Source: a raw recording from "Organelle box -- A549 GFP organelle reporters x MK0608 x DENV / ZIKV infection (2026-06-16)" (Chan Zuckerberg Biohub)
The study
Live human lung A549 cells carrying one GFP organelle marker and one mCherry virus reporter per well are filmed with or without dengue or Zika virus, and with the replication inhibitor MK-0608 or its solvent DMSO.

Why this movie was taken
It is one of 16 fields from well C5 (Zika virus plus DMSO vehicle), part of a systematic collection and not chosen for an event; fields may overlap. Other wells with this marker are uninfected or drug-treated. Top left: GFP-TOMM20, mitochondrial outer membrane. Top right: label-free phase, one plane. Bottom left: mCherry pAL17, a Zika translocation sensor; from general knowledge, such sensors are anchored in the endoplasmic reticulum and move to the nucleus when cut by the viral protease. Bottom right: merge, GFP green, mCherry magenta. Spinning-disk confocal; 0.353 µm per pixel; 4 frames, at 0, 6, 12 and 18 h after the first. Filming began a few hours after virus was added; exact delay and dose not given. GFP is a maximum projection that may miss part of the cells' depth. Gamma is 0.7, bright parts can saturate, and bleaching, drift and focus are uncorrected. Cells may move, divide or detach unseen between frames.

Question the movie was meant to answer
Do the sensor's location, the mitochondria and the cells change over 18 h with Zika virus and no drug, and if so how?

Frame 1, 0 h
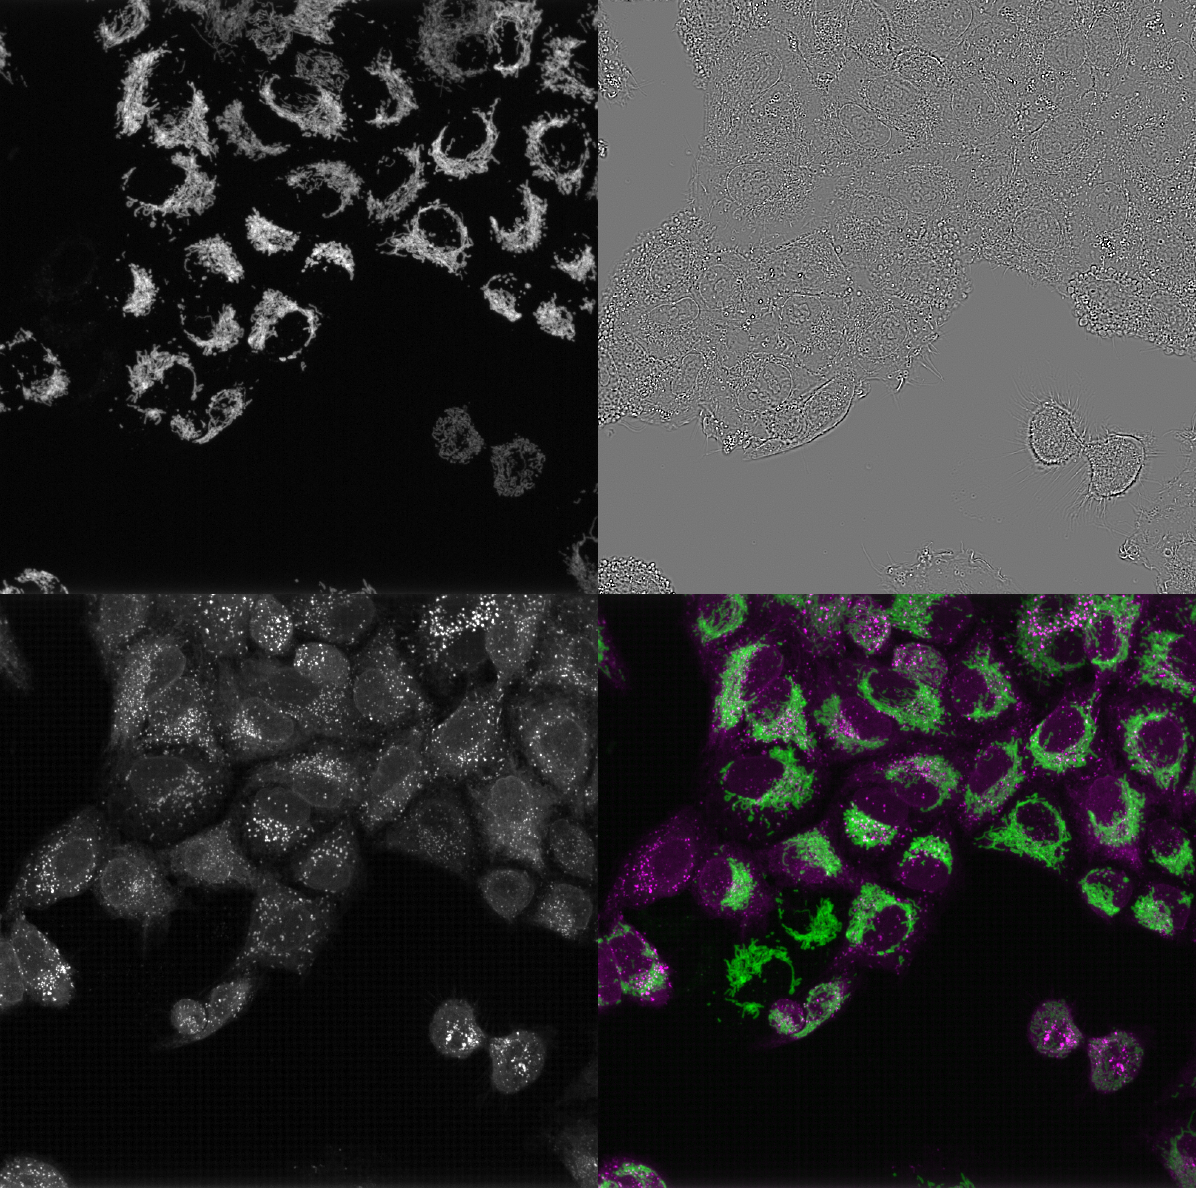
These A549 lung epithelial cells carry two reporters that could reveal Zika infection as it proceeds. Zika's RNA is translated at the endoplasmic reticulum (ER) into one polyprotein, which host proteases and the viral NS2B-NS3 protease cut into working parts. The same viral protease should release the sensor from its ER anchor and let it enter the nucleus. TOMM20 marks the mitochondria, which supply ATP and host antiviral MAVS signalling; in other work, flaviviruses alter their shape. With only DMSO present, replication is not blocked.

At this point most cells look healthy, spread in a cohesive, though incomplete, sheet. Their mitochondria form dense thread-like networks, often gathered in a crescent on one side of the nucleus. The sensor is mostly cytoplasmic, with a diffuse pool and many bright puncta, probably lysosomes or aggregates of mCherry. Many nuclei already hold a faint, even signal, but none clearly stands out as a bright filled nucleus, so there is no convincing sign of widespread protease activity yet. That faint signal may be baseline leakage or out-of-focus light. Two cells at the sheet's lower edge have mitochondria but almost no sensor, so they cannot report infection. In the open space, two rounded cells joined by a narrow bridge and fringed with fine fibres are probably daughters finishing division.

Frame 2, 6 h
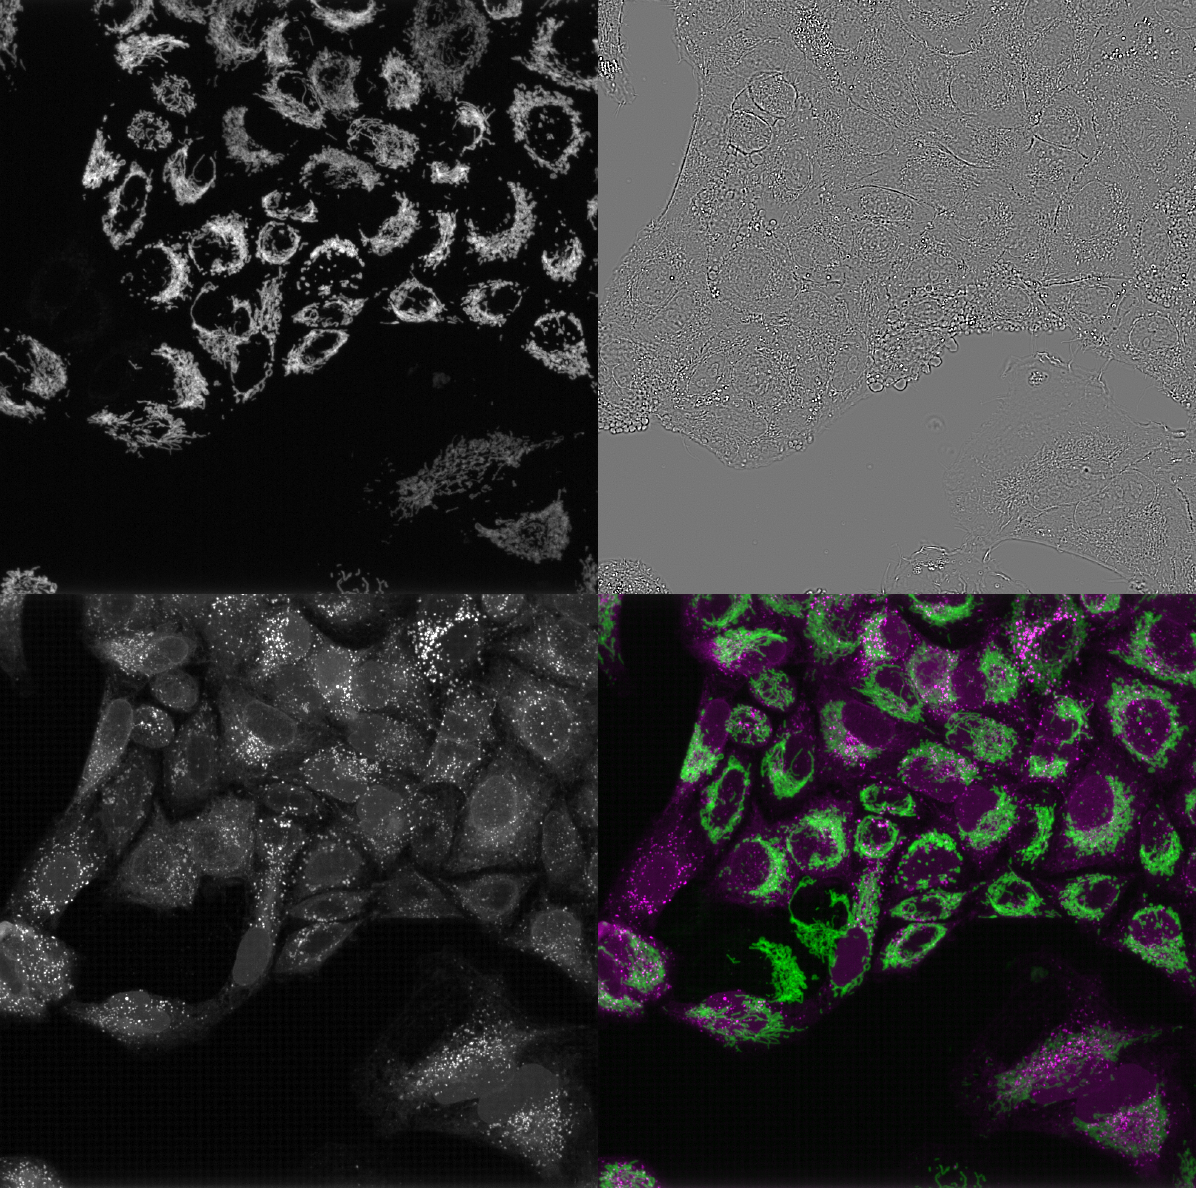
The cells are still dividing, spreading and moving, so any infection has not yet visibly damaged the population. The rounded pair in the open space has flattened into two broad cells, recognisable by their dim TOMM20, with mitochondria stretched along the cell bodies. This supports the earlier reading of daughters leaving mitosis and re-adhering. Within the sheet, two small rounded neighbours near the left margin are probably another recent division.

The sensor has shifted modestly in some cells: a few nuclei, including that of an elongated cell at the sheet's lower edge and those of both spread daughters, are now evenly filled and brighter than the thin, diffuse cytoplasm beside them, about twofold in the elongated cell. Early viral protease cleavage could do this, but so could a nucleus thicker than the thin cytoplasm around it, so it is suggestive only. Puncta persist.

Most mitochondria remain thread-like. One cell near the lower edge has round, separate mitochondria around its nucleus, probably from fission or stress. Its nucleus is evenly filled but only slightly brighter than its cytoplasm, so a link to Zika is open.

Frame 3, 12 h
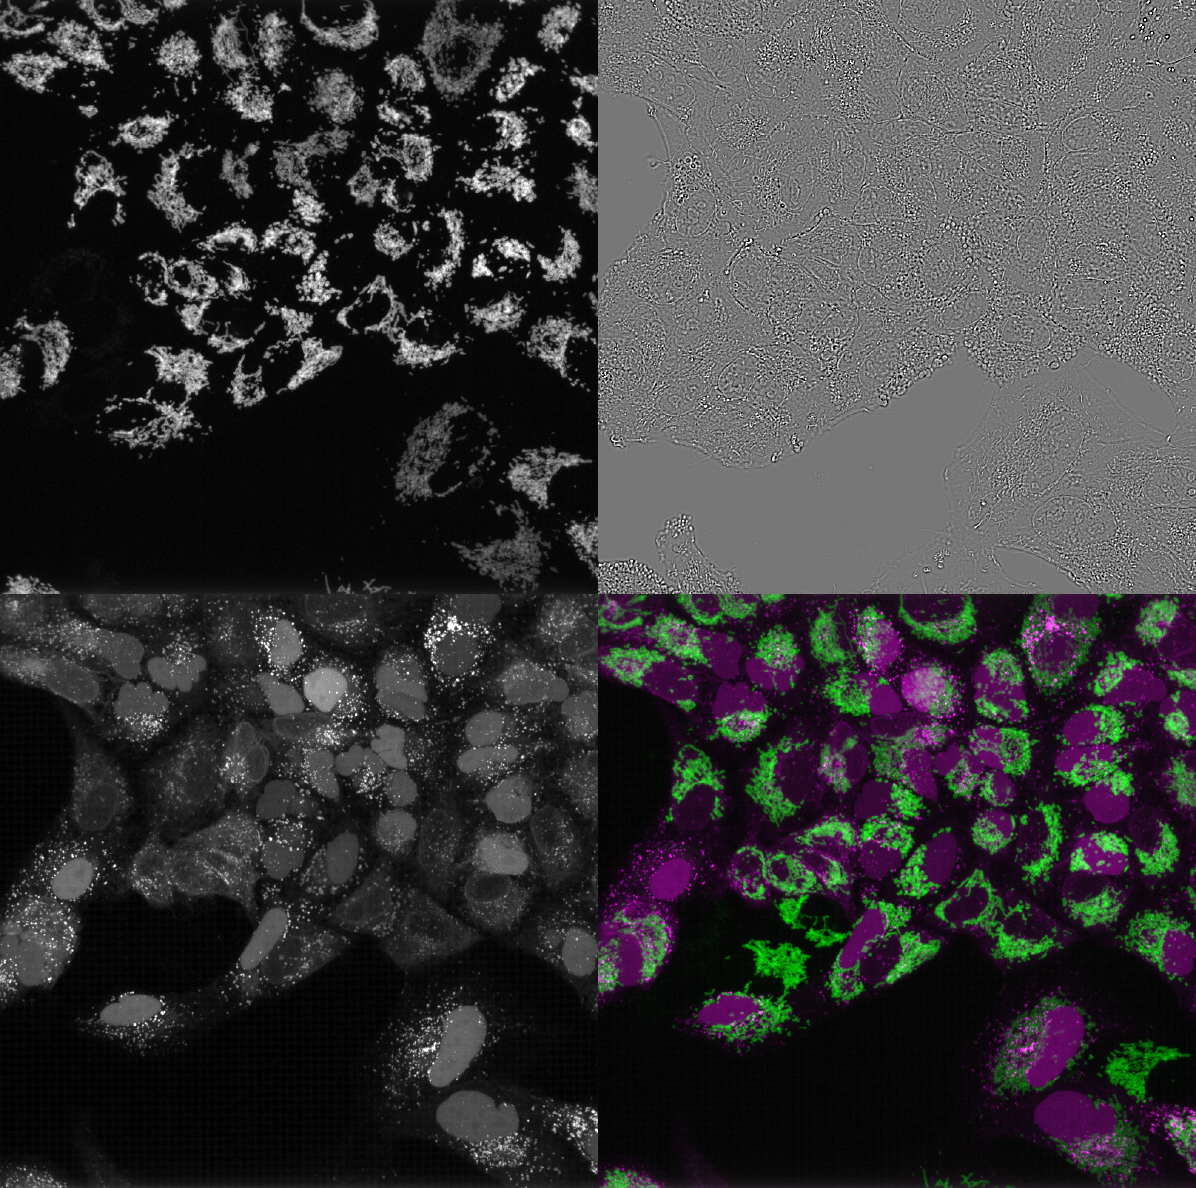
Viral protease is probably now active in most of the sheet: many nuclei have filled evenly with sensor while the diffuse cytoplasmic pool around them has faded. Nuclear thickness alone would not explain that reciprocal change; cutting the ER tether and importing the freed mCherry would. The elongated edge cell and both spread daughters flagged at 6 h now have nuclei about four to five times brighter than their cytoplasm, so those early signals were probably the start of cleavage. The neighbour that already had round mitochondria at 6 h has converted too, so its fission may have been an early effect of infection. Neighbours still differ: a cluster left of centre, a few cells at right and two cells at the lower edge keep cytoplasmic sensor and darker nuclei, consistent with later or no infection. Puncta persist, perhaps as a pool that cleavage does not release.

Mitochondria in many bright-nucleus cells are shorter and clumped beside the nucleus, while the two unconverted edge cells keep longer threads. Several converted nuclei are notched or lobed; in other cells, Zika's perinuclear compartment bends the nucleus into a bean shape (PMC8699624), but that cause is a guess here. The sheet remains attached, so sensor cleavage precedes any widespread cell loss.

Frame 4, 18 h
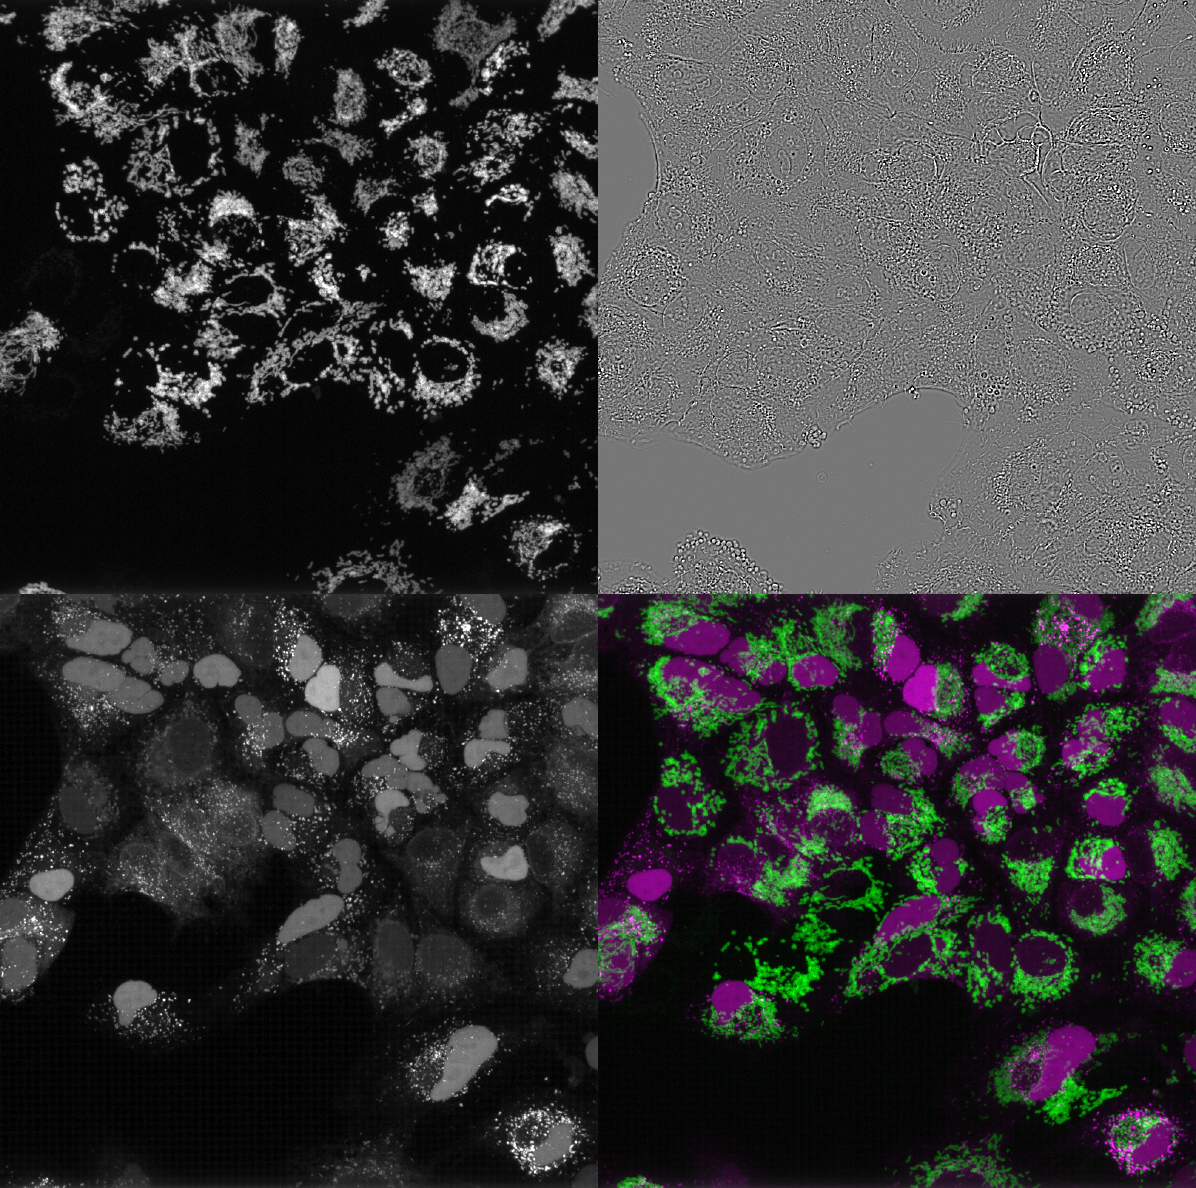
Infection is probably advancing on two fronts: converted cells are being remodelled, and some lagging cells are starting to release sensor. Many filled nuclei are now kidney- or crescent-shaped, pressed against a rounded zone ringed by mitochondria; the brightest, near the top of the sheet, has gone from round to notched. This strengthens the indentation reading. In astrocytoma cells, Zika gathers the ER into one large compartment beside a bean-shaped nucleus (PMC8699624), though no ER marker shows it here.

The two edge cells with darker nuclei at 12 h now appear to have nuclei about 1.5 times brighter than their cytoplasm, suggesting early cleavage. Their long mitochondrial threads have broken into shorter pieces around the nucleus. A sensor-poor neighbour also has more fragments, though without sensor its infection cannot be judged. A few cells left of centre and at right still keep cytoplasmic sensor.

The sheet stays attached and its edge has advanced, so widespread sensor conversion precedes mass death. One spread daughter can no longer be found; it may have moved out of view or detached. Uninfected fields filmed in parallel show no filled nuclei and keep longer mitochondria at 18 h, so Zika is the likely cause of both changes here.

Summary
A549 cells probably let Zika make its polyprotein at the ER, where viral NS2B-NS3 protease helps cut it. The same protease should free the tethered sensor for import into the nucleus. At 0 h the sensor is mainly cytoplasmic and punctate, while most mitochondria form thread-like networks beside the nuclei. By 6 h a rounded pair has spread as two daughters, and a few nuclei, including theirs, are evenly filled and brighter than nearby thin cytoplasm, which is ambiguous alone. By 12 h many nuclei have filled as the diffuse cytoplasmic sensor faded, so protease activity probably became widespread between 6 and 12 h. Neighbours convert unevenly, suggesting different infection times or viral loads. By 18 h more converted nuclei are notched or crescent-shaped around mitochondria-ringed zones, probably viral replication sites. Mitochondria are generally shorter, but also in some unconverted cells. Puncta persist, and the sheet stays attached and keeps spreading, so widespread sensor release precedes any mass death.

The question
The movie answers it well for the sensor and partly for the rest. Sensor relocation is clear: 0 h and 6 h form the baseline with weak early hints, 12 h shows widespread nuclear filling, and 18 h shows it sustained, with cytoplasmic sensor still in some cells. Mitochondria shift from long threads towards shorter, clustered pieces, mostly between 6 and 18 h (connected length falls by about a quarter), but cell to cell this tracks conversion poorly. Cells divide, spread and reshape their nuclei without obvious widespread loss, although some could leave unseen. Matched fields make Zika the likely cause: one uninfected field with DMSO and one with MK-0608 show no filled nuclei and no net mitochondrial shortening over 18 h, whereas a second field of this Zika well shows both changes. In two MK-0608-treated Zika fields, nuclei fill later, in fewer cells and more dimly. Sensor release therefore probably needs infection and is delayed, not abolished, when replication is inhibited. With few fields and one well per condition this is a comparison, not a statistic, and six-hour gaps leave the onset unresolved.

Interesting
Converted nuclei bend around rounded zones ringed by mitochondria (12 and 18 h). A replication compartment may press on the nucleus, as in astrocytoma cells, where Zika's compartment sits beside a bean-shaped nucleus (PMC8699624); crowding or natural lobing could contribute. Confidence is moderate for the shape change, low to moderate for its cause. Test by imaging an ER marker, double-stranded RNA and lamin, with and without microtubule disruption, since reports differ on whether these compartments depend on microtubules (PMC8699624, PMC10754076).

Some cells with darker nuclei also have short, separate mitochondria at 18 h, including a large one left of centre, and one cell had round mitochondria at 6 h before its nucleus filled by 12 h. This could be infection before detectable cleavage or a bystander interferon response; imaging stress is less likely, because uninfected fields filmed alongside kept their networks. Confidence is moderate for the mismatch. Test by staining NS3 or viral RNA after filming and by blocking interferon signalling.

The two daughters joined at 0 h both have evenly filled nuclei by 6 h and clearly bright ones by 12 h. They may have inherited virus or replication complexes from an infected mother, but widespread conversion makes coincidence plausible. Confidence is low from one pair. Test by filming every 15–30 minutes and comparing conversion times in sisters and unrelated neighbours.

